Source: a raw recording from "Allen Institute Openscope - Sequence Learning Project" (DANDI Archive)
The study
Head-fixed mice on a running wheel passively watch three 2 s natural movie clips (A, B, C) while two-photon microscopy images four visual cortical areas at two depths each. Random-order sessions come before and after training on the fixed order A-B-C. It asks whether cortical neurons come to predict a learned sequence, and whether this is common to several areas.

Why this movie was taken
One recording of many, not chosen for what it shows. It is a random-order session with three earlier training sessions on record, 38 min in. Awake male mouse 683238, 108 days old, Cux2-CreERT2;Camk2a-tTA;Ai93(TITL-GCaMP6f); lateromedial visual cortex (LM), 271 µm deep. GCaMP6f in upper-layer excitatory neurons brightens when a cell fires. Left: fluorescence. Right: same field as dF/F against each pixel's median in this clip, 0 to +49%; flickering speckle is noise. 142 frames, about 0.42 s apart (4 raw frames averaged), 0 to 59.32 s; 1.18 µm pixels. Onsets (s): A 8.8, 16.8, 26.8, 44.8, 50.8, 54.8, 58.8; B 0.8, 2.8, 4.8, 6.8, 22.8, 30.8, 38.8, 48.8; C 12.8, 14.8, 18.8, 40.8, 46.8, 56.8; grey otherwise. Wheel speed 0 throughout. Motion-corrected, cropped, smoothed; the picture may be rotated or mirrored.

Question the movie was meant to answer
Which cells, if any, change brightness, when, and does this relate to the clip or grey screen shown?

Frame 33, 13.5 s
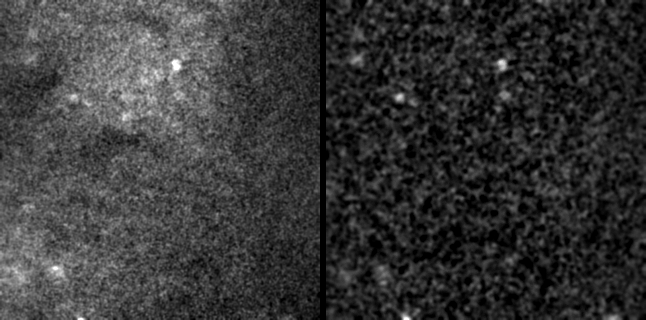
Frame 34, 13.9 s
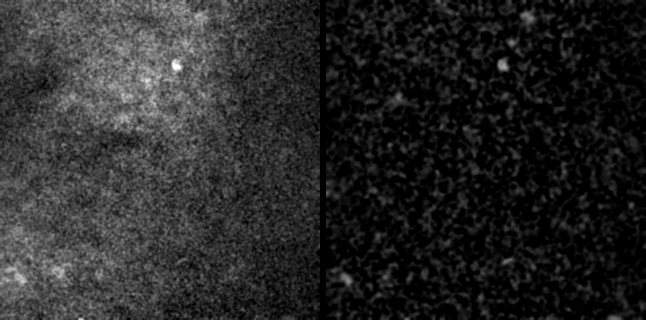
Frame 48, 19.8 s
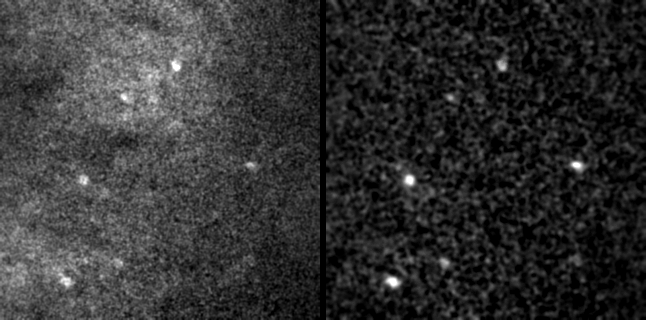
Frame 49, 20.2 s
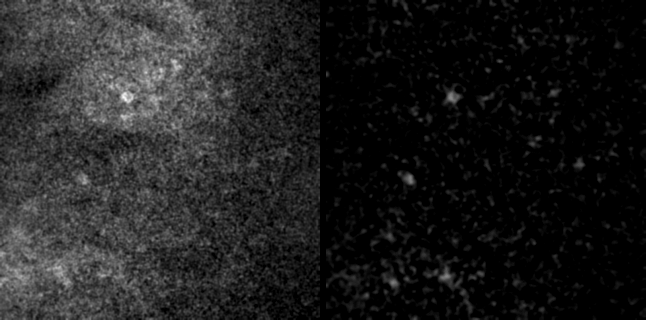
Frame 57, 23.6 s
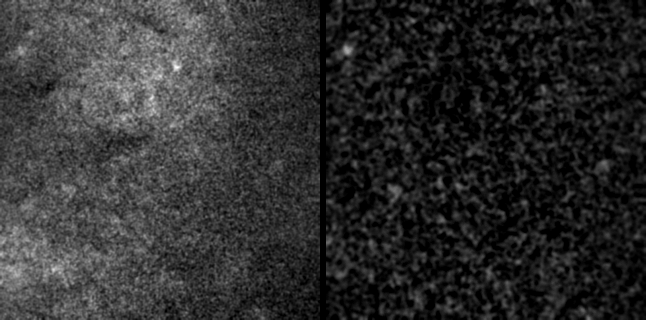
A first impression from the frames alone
C recruits somata after A or grey, but hardly any after B, its trained predecessor. The notes tested repetition but did not sort C by predecessor. Onset times plus frames give: grey then C, group at 13.5 s; A then C, groups at 19.8 and 47.5 s and a smaller set at 57.2 to 58.1 s; C then C, almost none at 16.0 s; B then C, no strong new cell at 41.7 s. Established: expected or repeated stimuli can evoke reduced cortical responses. Inference: the pattern has the direction expected if A-B-C training made C after B predictable. The only B-to-C trial also follows the large grey bout, so adaptation or brain state could explain it, and this is one trial. It is a hypothesis for the full session, not evidence of learning.

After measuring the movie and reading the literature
Few cells after B before C: unproven
In one minute of recording only one new visual-cortex cell lit up when clip C followed its trained predecessor B, but this happened once, five of the other 28 trials were as quiet, and three further B-to-C trials in other movies were not quiet, so it is no evidence of learned prediction.

What could not be tested comes first: no pre-training movie, no whole-session sort and no pupil trace were available, so neither learning nor arousal can be tested as a cause.

The first reader sorted six presentations of clip C by the stimulus before them and saw groups of cells after A or grey but hardly any after B, the trained predecessor. The flashes are real: 74 positive peaks above z 6, no negative ones, almost no shift. Newly active cells number 6, 9 and 6 after A, 4 after grey, 1 after C and 1 after B. The supplied dF/F panel, counted separately, gives the same order at its lower threshold. The grey trial is insecure, 1 to 5 cells depending on method, and C after C, never a trained step, is about as empty as C after B.

The interpretation is not supported. Six of 29 trials, the B-to-C one included, have one new cell or none, and B-to-C lies in a lull: the next grey also has 1. In other movies 3 of 3 B-to-C trials are at or above the movie median (5 in the same LM field; 8 and 9 in V1 of another mouse). Cells active in this movie's C trials form no detectable repeatable group (p=0.29), although the test finds one in V1 movies of other mice. Its power was measured: an implanted group of 5 cells firing in 80% of C trials was found 40 of 40 times, at 50% only 16 of 40. A dependable C response is excluded, a weak one is not; across sessions weak C similarity does appear (time-binned p=0.010, mean p=0.075).

Higher recruitment of C after A looked like a lead (p=0.057 in this movie). It vanishes elsewhere: in the same LM field p=0.52, all other random-order movies tested p=0.84, with V1 reversed.

Processing: averaging four frames to 0.42 s can hide brief weak events but treats all trials alike. Motion correction and framewise gain were checked. The median baseline mutes cells active for most of the minute, such as the one at x=174,y=63, equally for all Cs. The excerpt is the real limit: 60 s give one B-to-C trial, and a neighbouring plane, area or minute may differ.

The nearest paper opened, PMC10849505, trained ABCD gratings in V1 and found little substitution error. Sparse, variable natural-movie responses are known in V1 (PMC8397750) and are the ordinary account. Nothing new is established. That internal state sets the lulls is inference; the numerical support for slow bouts is modest (autocorrelation 0.17, 0.39, 0.15).

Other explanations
1. Learned suppression of C after B (about 2%). For: direction of 1 trial, and the V1 leave-one-out score of one B>C trial is low (0.18). Against: 3 of 3 B>C trials in other movies are ordinary; another V1 B>C trial scores 1.2, second highest of 9; C>C, untrained, is as low as B>C. Pre-training test impossible here.
2. Extra recruitment of C after A (about 3%). For: 3 of 3 A>C trials in this movie. Against: not seen outside it (LM 4 A>C vs 9 other C, p=0.52; all but main, p=0.84; V1 reversed, 2, 9, 4 vs 8, 10, 12, 9, 2, 9). The pooled LM p of 0.025, 0.052 when stratified by movie, comes from the main movie. A>grey and A>B are not raised (0.63, 0.62 of mean), so A does not carry over generally.
3. Adaptation after the 35-39 s grey bout (about 6%). For: it precedes the lull. Against: B at 38.8 s still recruits 4. Cannot be separated from a lull with one trial.
4. Imaging or processing artefact (<1%): see full report.

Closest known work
Nearest: PMC10849505 (opened, passages). Passive multi-day ABCD training, two-photon L2/3 of mouse V1. Same: trained versus altered order; little or no substitution error, raised activity at omissions, sparser responses after training. Differs: gratings, V1, pre/post comparison, many trials.
PMC9981605 (opened, passages): unexpected gratings raise V1 gain; adaptation plus expectation modelled. Differs: within-session rotation of gratings.
PMC12803279 (opened, passages): local versus global context in V1; a predictable local deviant gives no excess response. Differs: oddball sequences.
PMC8397750 (opened, passages): V1 natural-movie responses are sparse, with high trial-to-trial variability. Same: the ordinary account used here. Differs: V1, longer movie, no order training.
PMC7018721 (not opened, abstract): sparse, variable V1 responses to natural images.
Left as new: nothing established.

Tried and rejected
Drift, noise and gain artefact. Three lags and two thresholds, and the dF/F panel as a separate count. Generic carry-over from A. A>C lead outside the movie that suggested it: gone. C ensemble suppressed by B: no within-session ensemble found, with power measured by implanting ensembles; leave-one-out scores are A>C 0.62, -0.18, -0.26, B>C 0.02. Aligning the LM field across three sessions (correlation 0.87, 0.73): two C-preferring cells, too few events to sort. The reliability test in a check returned NaN and is void; a check replaces it.

